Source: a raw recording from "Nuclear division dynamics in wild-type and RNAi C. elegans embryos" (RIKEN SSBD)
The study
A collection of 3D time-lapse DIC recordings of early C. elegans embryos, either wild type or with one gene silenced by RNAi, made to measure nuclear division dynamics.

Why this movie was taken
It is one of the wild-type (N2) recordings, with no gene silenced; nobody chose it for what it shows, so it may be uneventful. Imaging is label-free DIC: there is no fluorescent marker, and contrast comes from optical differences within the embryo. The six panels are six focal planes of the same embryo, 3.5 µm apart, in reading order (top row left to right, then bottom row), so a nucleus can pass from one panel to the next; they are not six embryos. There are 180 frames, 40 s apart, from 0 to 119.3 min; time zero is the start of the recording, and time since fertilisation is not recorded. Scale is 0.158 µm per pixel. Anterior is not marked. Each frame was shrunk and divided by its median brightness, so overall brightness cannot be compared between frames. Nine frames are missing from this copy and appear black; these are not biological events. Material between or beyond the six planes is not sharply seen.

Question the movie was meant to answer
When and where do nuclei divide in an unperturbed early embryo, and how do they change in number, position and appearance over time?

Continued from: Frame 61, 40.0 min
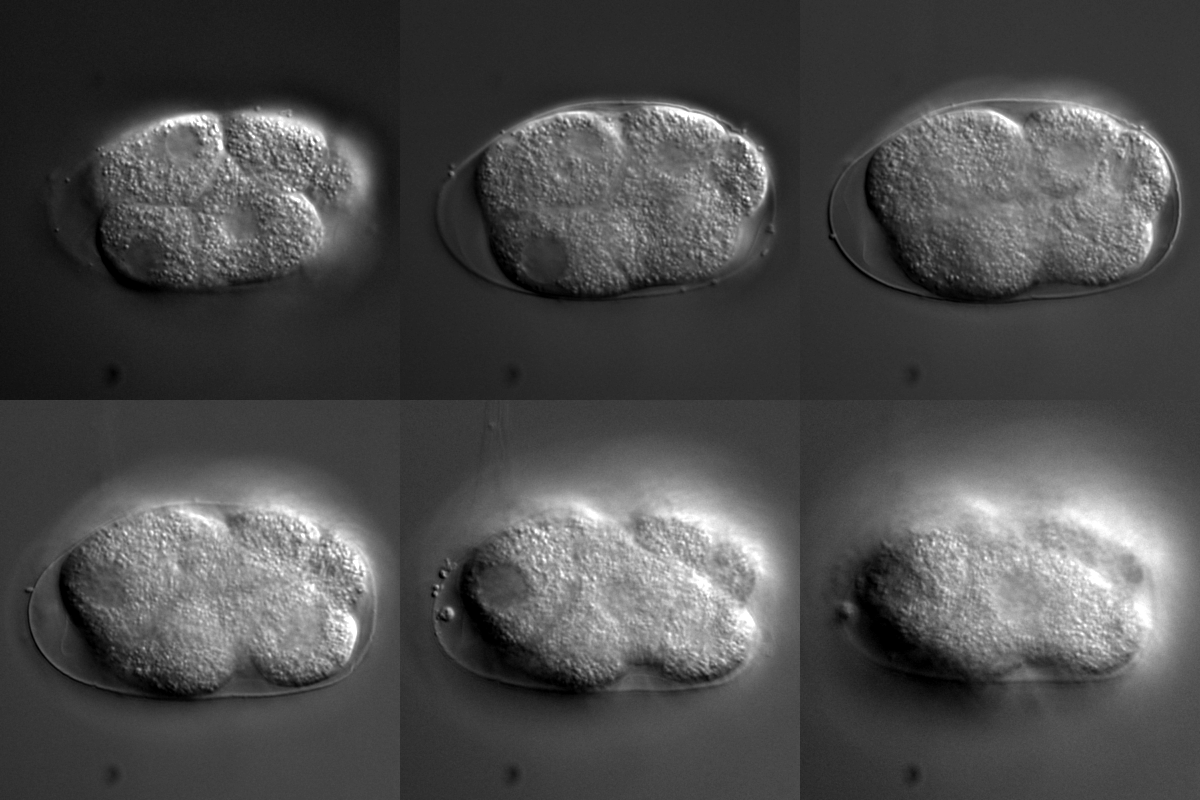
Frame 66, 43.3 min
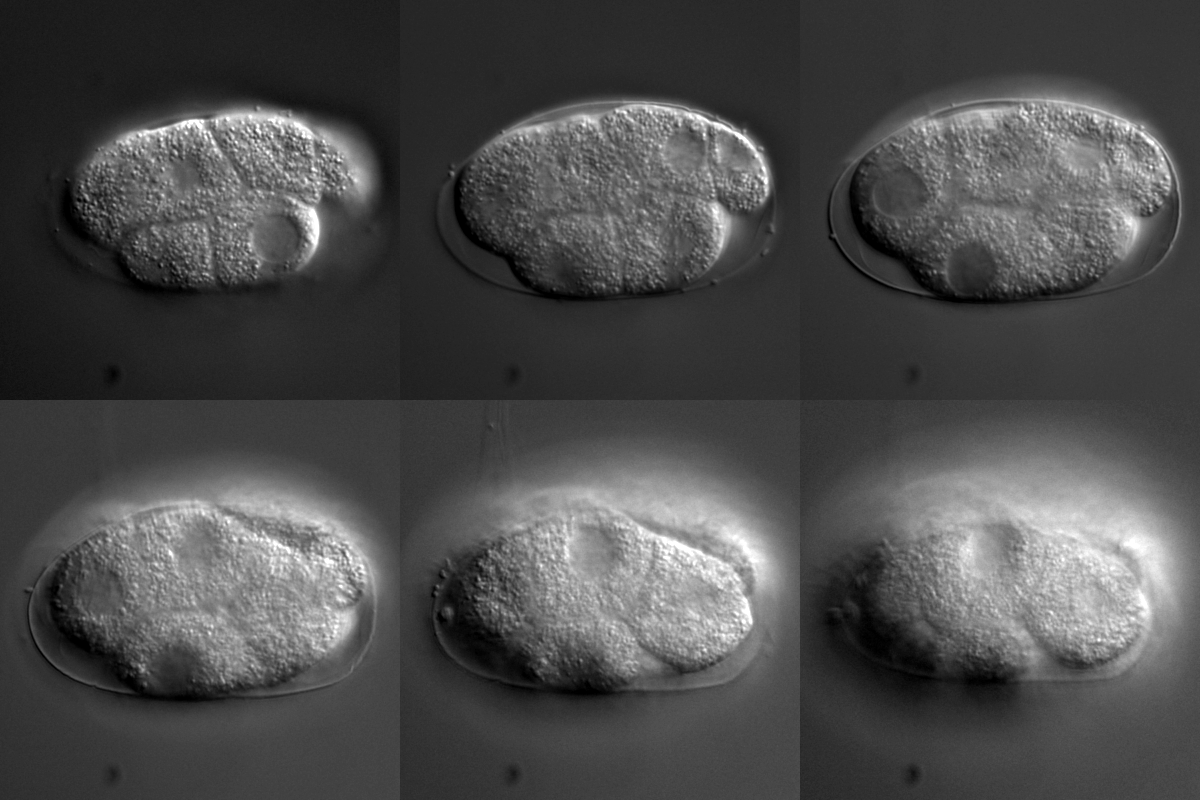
The embryo has reached the eight-cell stage: P2 has finished dividing into a small P3 and a larger C. Its posterior notch became a deep cleft by 40.7 min, and by 42.0 min C bulged into the deepest planes with a clear border against the neighbouring AB daughter. By 43.3 min a smooth nuclear area marks P3 in the second plane and a faint one marks C. P3 stays pressed against E, whose nucleus is now distinct, supporting the earlier assignment.

The cells are also shifting around the long axis. The deep anterior AB nucleus rises from the fifth plane to the third, the near anterior one sinks to the third and fourth, and the deep posterior one moves ventrally. The shared sense of turning suggests the embryo is rolling within its shell, but E barely moves, so cells probably also slide past one another as C expands and contacts relax. The MS-E notch flattens. All four AB nuclei remain visible, indicating interphase.

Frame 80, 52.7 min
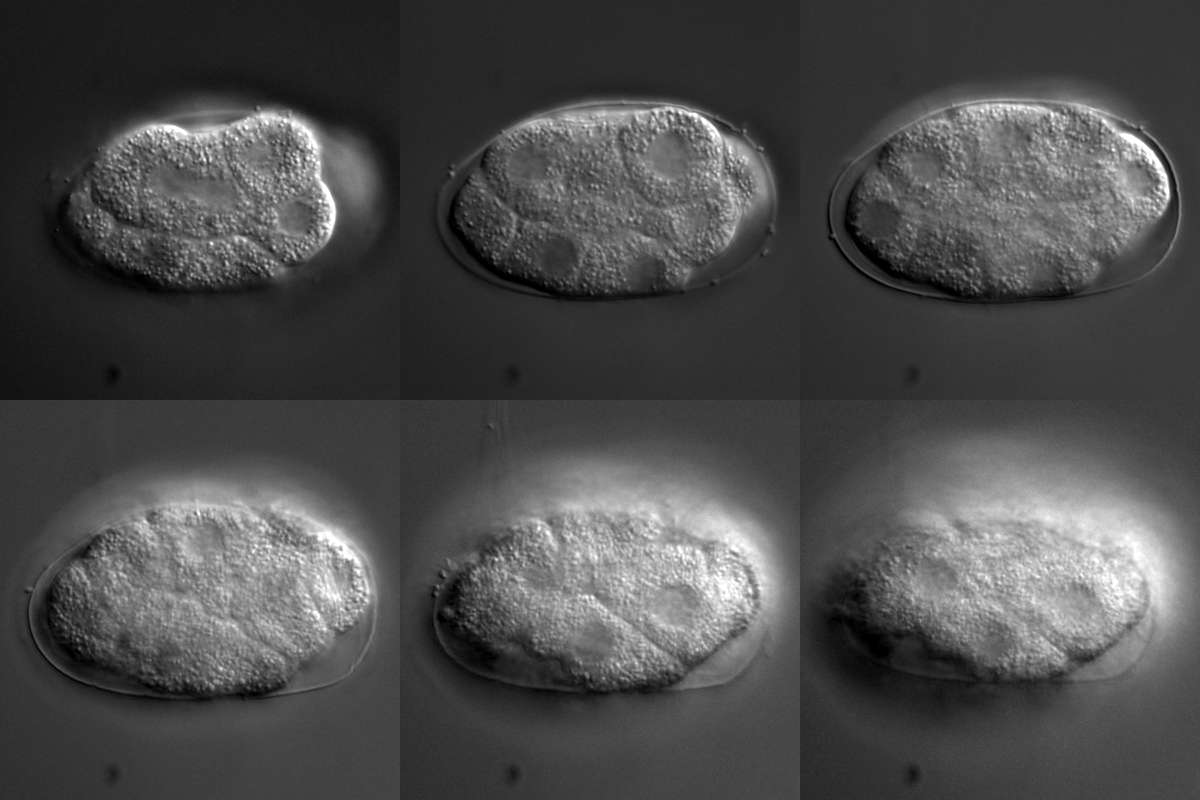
The four AB granddaughters have divided nearly together, bringing the embryo from eight to twelve cells, and MS is now entering or passing through mitosis. AB nuclei soften by 44.7 min and their discs are gone by 46.7 min, consistent with envelope breakdown. New notches and boundaries separate daughters by about 48.0 min, and round nuclei return through 49.3-51.3 min. Spread across the near, middle and deepest planes, they fit about eight AB cells, though not every one is sharp.

MS follows: its nucleus is still round at 51.3 min, but by 52.7 min an elongated granule-poor zone replaces it, probably a spindle along the long axis. A dip in the ventral surface beside it could be early furrowing or MS rounding away from E.

E and C keep large, distinct nuclei, as does the probable P3, now in the third plane. Lineage-specific cell-cycle timing is therefore spreading division: AB first, then MS, with E, C and P3 still in interphase.

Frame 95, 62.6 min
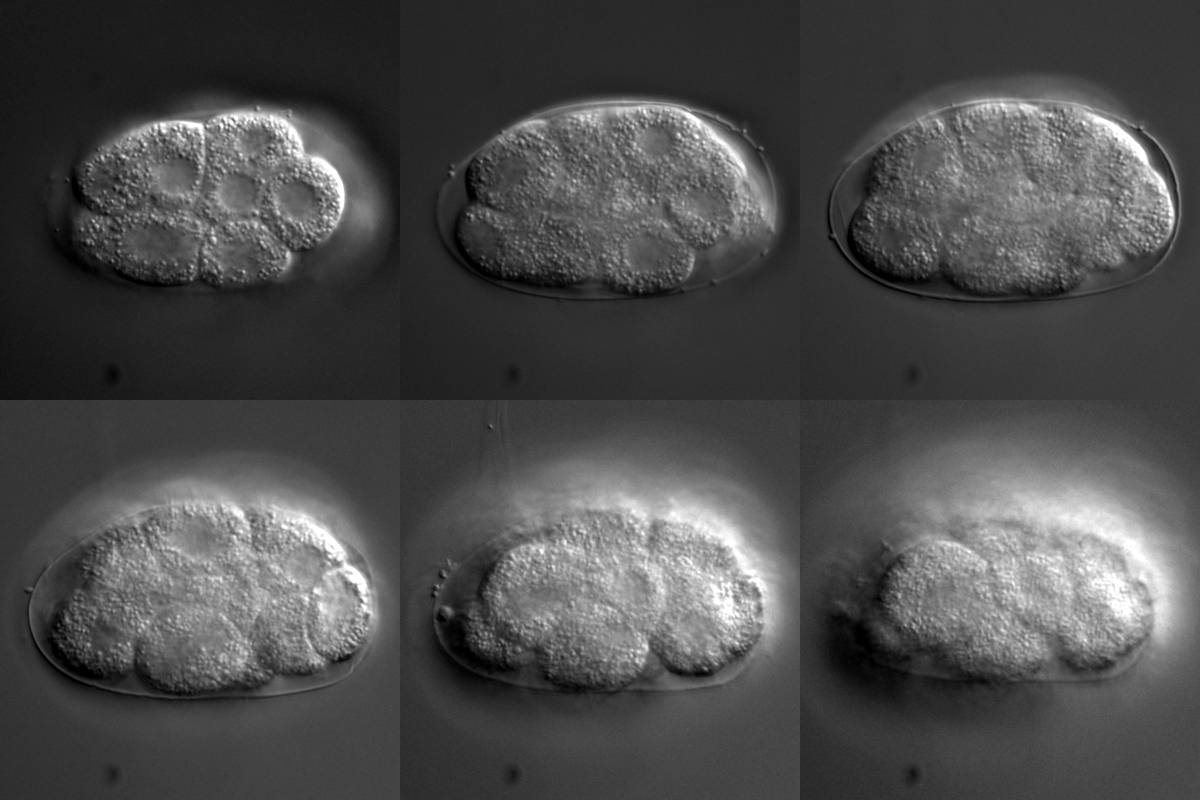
The embryo has passed from twelve to about fifteen cells as MS, E and C divided in turn, and the AB cells are now entering their next mitosis. The dip over MS was its furrow: by 54.7 min it cut deeply through the middle of the former spindle zone, and round nuclei marked both daughters by 56.0 min. E had lost its nuclear outline by 54.7 min and was notched near the posterior end by 56.0 min. C followed, with a broad clear zone at 56.0 min and a separate rounded daughter in the deepest planes by 59.3 min.

The AB nuclei, sharp at 59.3 min, have since mostly become hazy or elongated clear zones as the cells round up, consistent with near-synchronous envelope breakdown; their cleavage is not yet evident. MS and E daughters keep discrete nuclei. The probable P3, now in the fourth plane, has not visibly divided, in keeping with its slow germline cycle. In other work, E's daughters ingress at about 26 cells; no ingression is visible here.

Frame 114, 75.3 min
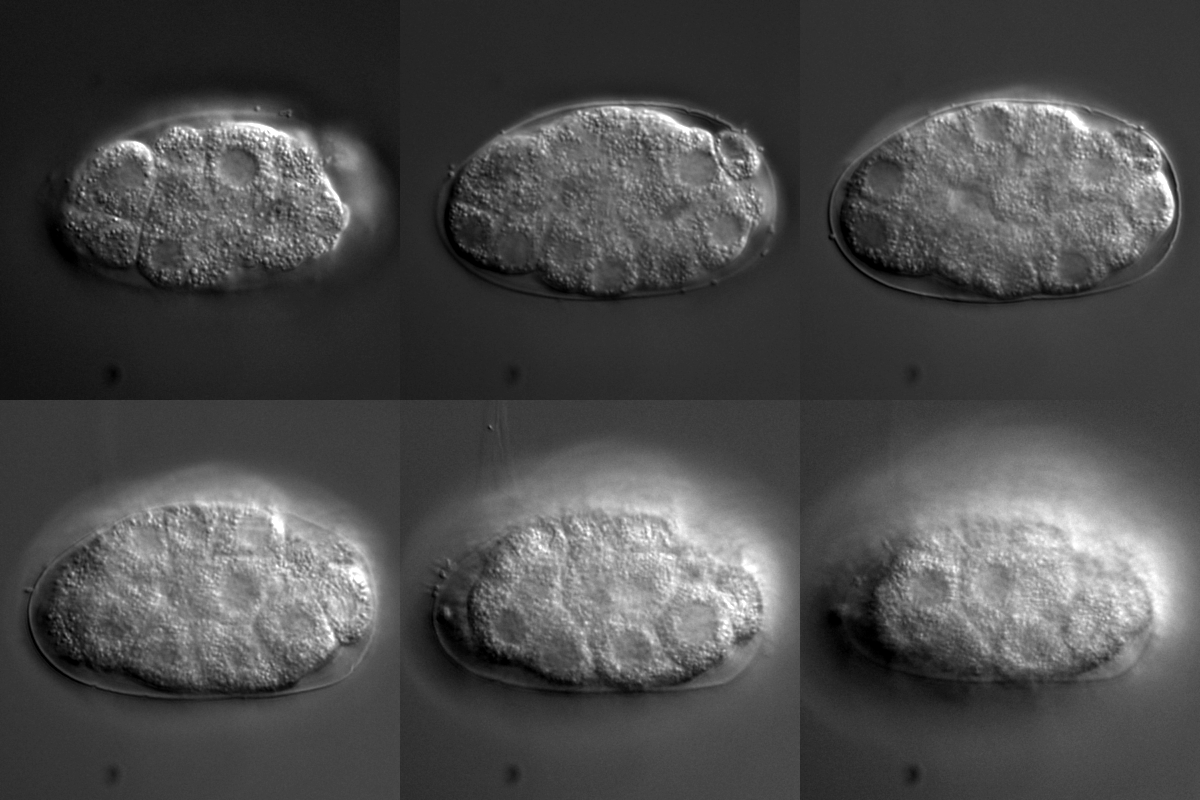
The eight AB cells have completed another near-synchronous division, giving about sixteen, and the germline cell P3 and both MS daughters have divided in turn, bringing the embryo to about 26 cells. The elongated clear zone in one near AB cell was split by a new boundary by 64.6 min, and notches appeared elsewhere. Small round nuclei reformed from about 66.6-69.3 min and are now scattered through most planes. They are generally smaller than the previous generation's, as expected when cleavage partitions a fixed volume without growth.

P3, at the posterior pole, divided unequally at about 64-65 min, roughly 24 min after its birth. A small, coarsely granular cell pinched off on its ventral side beside E's posterior daughter, and a larger one stayed at the pole; by 68.7 min both held a nucleus. They fit P4, which inherits the germline, and D. The small rounded cell now beneath the posterior eggshell is the presumed P4.

Both MS daughters follow the AB wave. The central one's nucleus grew broad and hazy from 69.3 min, the anterior one's from 71.3 min, and both discs were lost near 73 min. A new boundary cuts behind the anterior cell by 74.0 min, but full separation of the central one is not clear. Two neighbours keep large sharp nuclei and are probably the E daughters, Ea and Ep. In other work their cycle lasts about 40 min, against 22-24 min for the MS daughters [PMC4152275], and their ingression begins at this stage; neither nucleus has moved inward yet.

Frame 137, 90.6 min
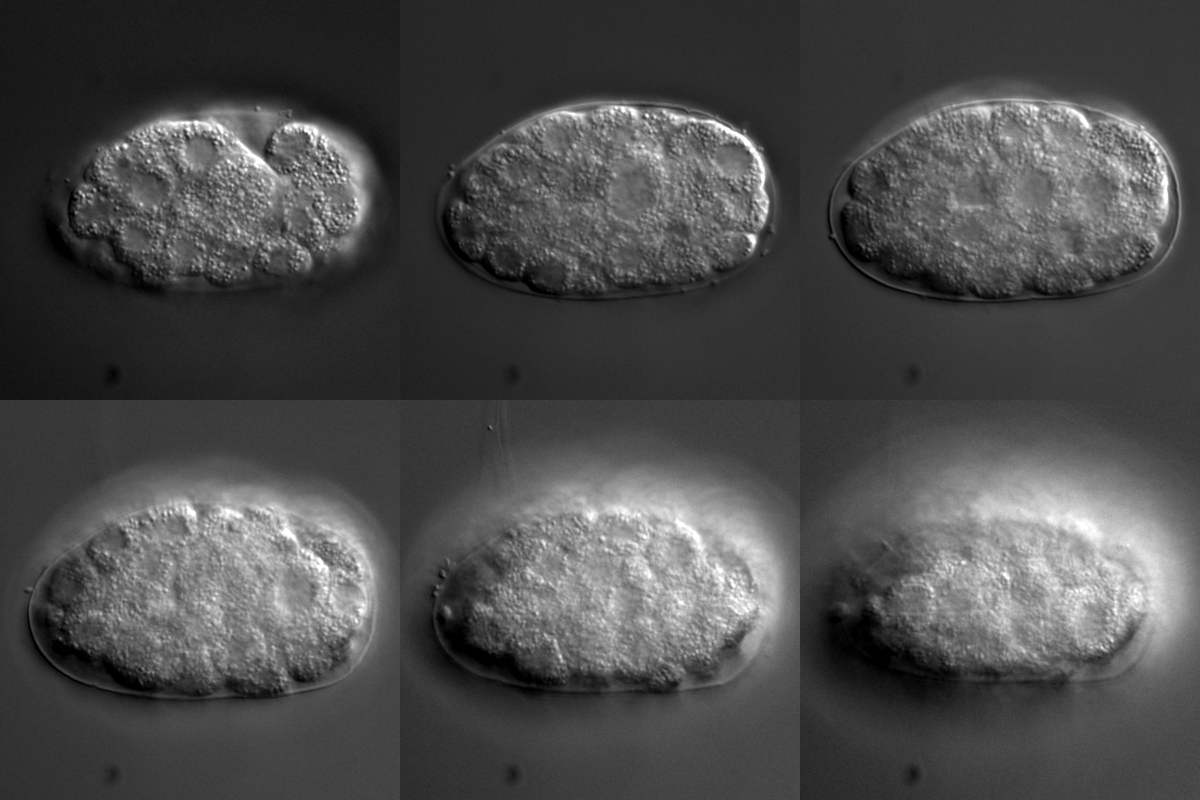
The embryo has probably begun gastrulating while most AB cells enter or complete another mitosis. The two large, slow-cycling nuclei, probably Ea and Ep, both move inward. Ea's is sharpest in the first plane until 83.3 min, in the second from 84.0 min and in the third by 90.6 min; Ep's passes from the second plane to the third at about 86 min and the fourth by 89-91 min. Each has sunk about 7 µm with little sideways movement. Two anterior neighbours stay in the first plane and the granular cell behind Ep rises toward it, so rolling or tilting of the whole embryo cannot explain both. In other work, Ea and Ep ingress from the ventral side from the 26-cell stage, as apical actomyosin contracts and neighbours extend over them [PMC3583717]; that cover is not evident here.

A deep posterior cell, probably a C daughter, lost its large nucleus at about 82 min, ahead of the AB cells. Many other nuclei, sharp through 82.6-85.3 min, have blurred or vanished by 88-89 min. Small bulging cells now scallop the outline, so the count is probably rising toward 40.

The coarsely granular cell, the presumed P4, rises into the first plane behind a deepening cleft that separates it from the sinking E daughters. The cleft is probably where their shrinking outer surfaces draw in.

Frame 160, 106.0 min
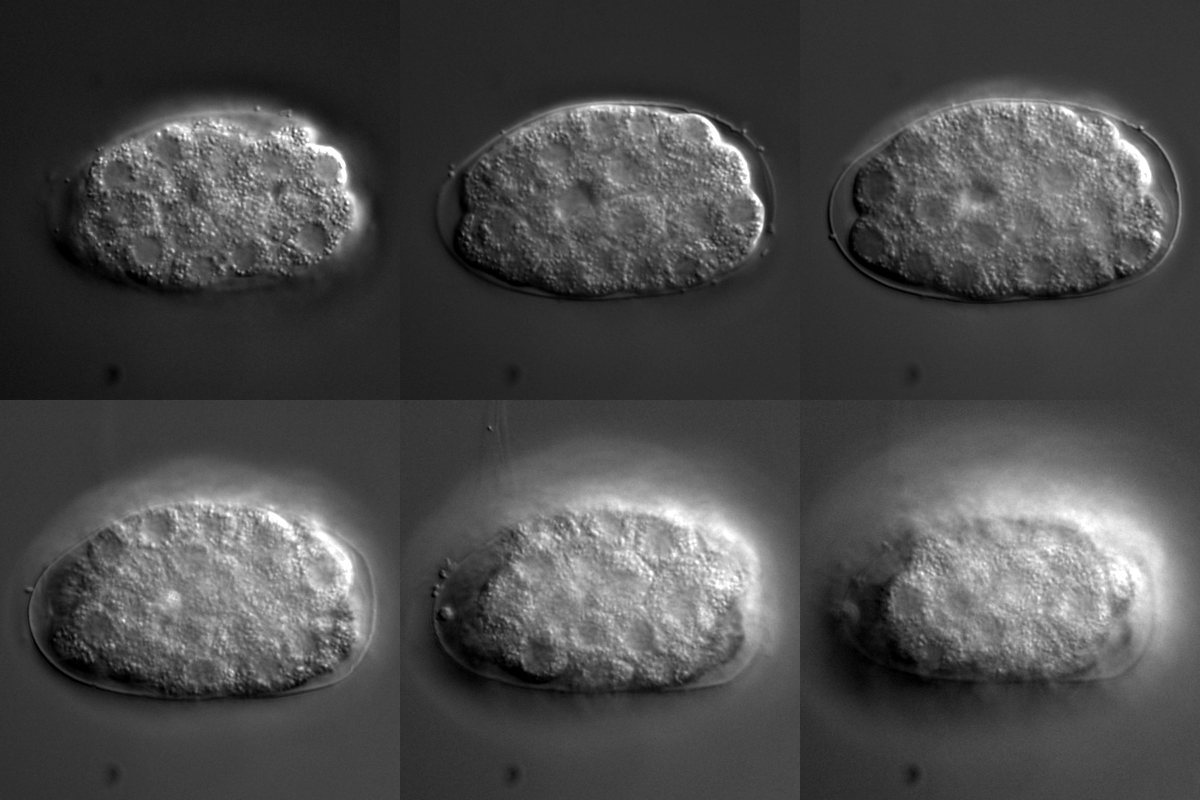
The embryo has finished the AB mitoses that were under way and closed its posterior surface cleft, while the two sunken E daughters have probably divided inside. Discrete round nuclei spread across the first plane from 96.0 min, and by 106.0 min small discs appear in several planes, so most cells look back in interphase. Overlap between planes prevents a reliable count, but it is probably above 40.

Ea's nucleus widened to a hazy zone by 92.0 min and lost its disc by about 93 min; Ep's faded a minute or two later, in the fourth plane. This fits envelope breakdown rather than further sinking. It comes about 19 min after the MS daughters lost theirs, matching the interval reported between the MS-daughter and E-daughter divisions [PMC4152275], which supports the identities. Round nuclei reappear in the second and third planes nearby by 98-103 min, but were not traced to them.

The cleft is still deep at 93.3 min and shallows through 98.6 min as the granular cell behind it, probably P4, moves forward about 4 µm. In other work P4 crawls over Ep by forming blebs toward the gastrulation cleft, and it joins a rosette of cells that seals over Ea and Ep [PMC3583717]. Small nuclei now ring their former position, which fits such covering, but no contact line is resolved.

An angular, shape-changing spot just anterior of the sunken Ea, spanning the second to fourth planes, is probably a blastocoel gap; a polar body would stay round.

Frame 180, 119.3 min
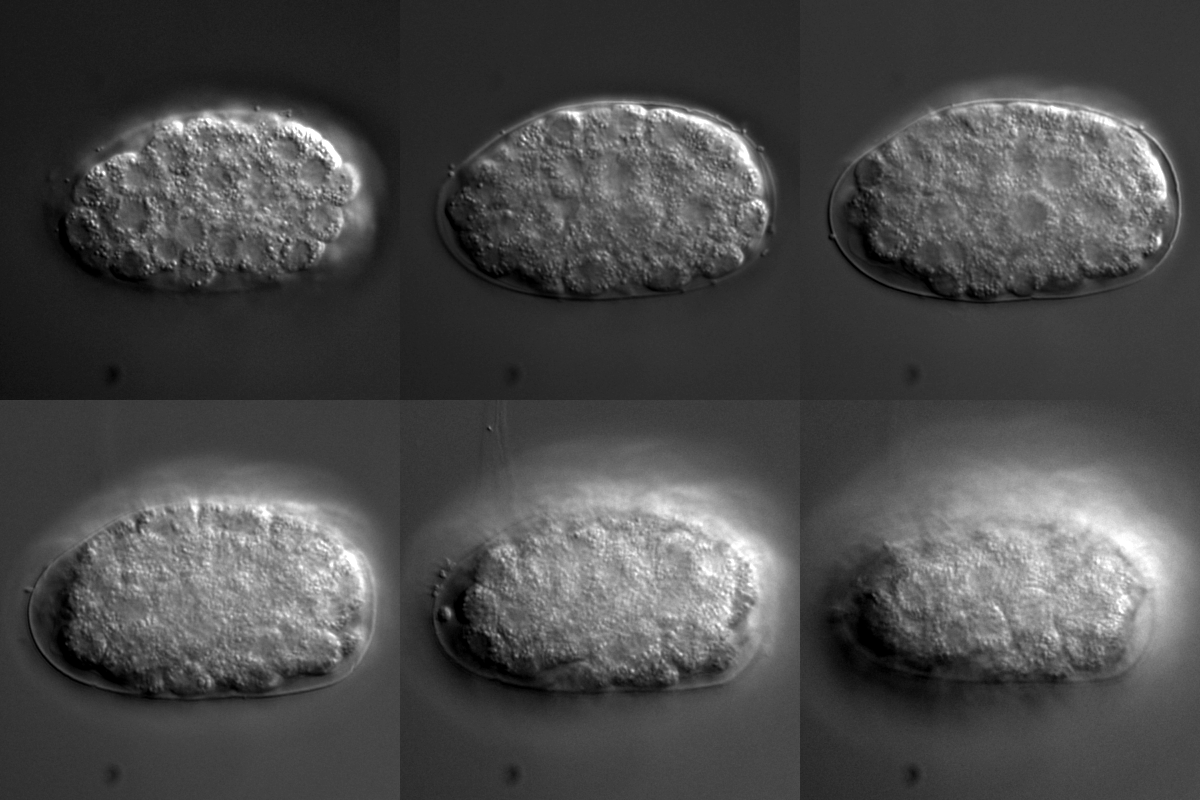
The AB cells have gone through another near-synchronous division, their sixth round in this recording counting AB's own, so the embryo has probably passed about 80 cells. Nuclei stay discrete through 110.6 min, then most blur or vanish across the planes by 112.6-114.6 min, consistent with envelope breakdown. Small rounded cells appear first at the anterior end by 114.0 min and scallop much of the outline by 117.3 min, and by 119.3 min many small discs crowd the first plane, marking reformed nuclei. This wave follows the last by roughly 25 min, against 15-17 min between the waves that produced eight and then sixteen AB cells, so the cycle has slowed.

Two large round nuclei now lie centrally in the third plane, near where the E daughters sank. They may be gut precursors, but their origin was not traced.

The interior gap narrows to a slit and is gone by 115.3 min, as expected of a blastocoel squeezed shut by rearranging cells. The posterior outline has smoothed further. Surface sealing over the ingressed cells remains unresolved as the recording ends.

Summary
The wild-type zygote partitions a fixed volume into ever smaller cells, with each lineage running its own cell-cycle clock. The pronuclei centred and turned by 1.3 min, their envelopes faded by 2.7 min, the spindle shifted posteriorly by 5.3 min, and an unequal first cleavage followed near 6 min. AB divided about two minutes before P1, giving four cells by 22-25 min. ABa and ABp divided around 33 min, EMS around 36-37 min and P2 around 40 min, making eight cells. In other work, PAR polarity and P2 signalling establish such timing and fate differences; neither is visible here.

AB descendants then divided in near-synchronous waves near 48, 64, 90 and 116 min, six rounds including AB's own division. MS, E and C divided between about 53 and 60 min, P3 unequally at about 64-65 min, and the MS daughters entered mitosis near 73 min. From about 84 min the two presumed E daughters moved inward, probably as gastrulation began, and lost their nuclear discs near 93-95 min. Adhesion and cortical rearrangement probably kept the cells compact. The recording ended with probably more than 80 cells.

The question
The movie answers this clearly to about 15 cells, and in outline to about 26. Each nucleus swells as a smooth disc, loses its outline at mitosis, then reforms as two. Key frames are 2.0-6.0 min (one to two cells), 17.3-24.7 (four), 30.0-43.3 (eight), 44.7-51.3 (twelve), 53-60 (fifteen) and 62-75 (about 26). Division begins along the long axis, then spreads through depth as AB leads EMS and P2. Nuclei become smaller and more numerous, and after 84 min two large ones come to lie inside the embryo.

After about 75 min, six planes, overlapping nuclei and blur prevent reliable counts or full lineage tracing. A single missing frame at 4.0 min falls in the first mitosis. Early cells are named by following them from the first divisions; names after about 60 min rest on position, size and timing.

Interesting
1. AB cycles lengthen. Envelope loss recurs every 13-17 min through the fourth wave (near 62 min), then about every 25 min (87-89 and 112-114 min). In other work AB cycles lengthen gradually as cell volume falls, with an exponent of about 0.27, and this scaling persists in embryos of altered size [PMC4309120]. That predicts about 20% per halving, whereas the step here is nearer 50%. Zygotic transcription or depletion of maternal regulators could add to the volume effect. I am fairly confident of the lengthening, but not that one embryo shows a true step. Timing S phase with histone and PCNA reporters in many embryos, with and without transcription, could test this.

2. Furrows often cut from one side: the zygote's at 5.3 min, P1's at 20.7-21.3 and EMS's at 36.0-37.3. Neighbour contacts or the eggshell may bias ring closure, but the zygote has no neighbour, so contact alone cannot explain it. I am moderately sure, as few planes are sampled. Myosin imaging with shells removed or cells isolated would separate these causes.

3. Two large nuclei each sink about 7 µm between 84 and 91 min while anterior neighbours stay superficial and the presumed P4 rises behind them. Ingression of Ea and Ep is the likeliest reading, because both then lose their discs about 19 min after the MS daughters, as reported for E daughters [PMC4152275]. Nuclear movement within the cells is not excluded, since their outer surfaces are not resolved. An *end-1* reporter with membrane and myosin markers would decide.

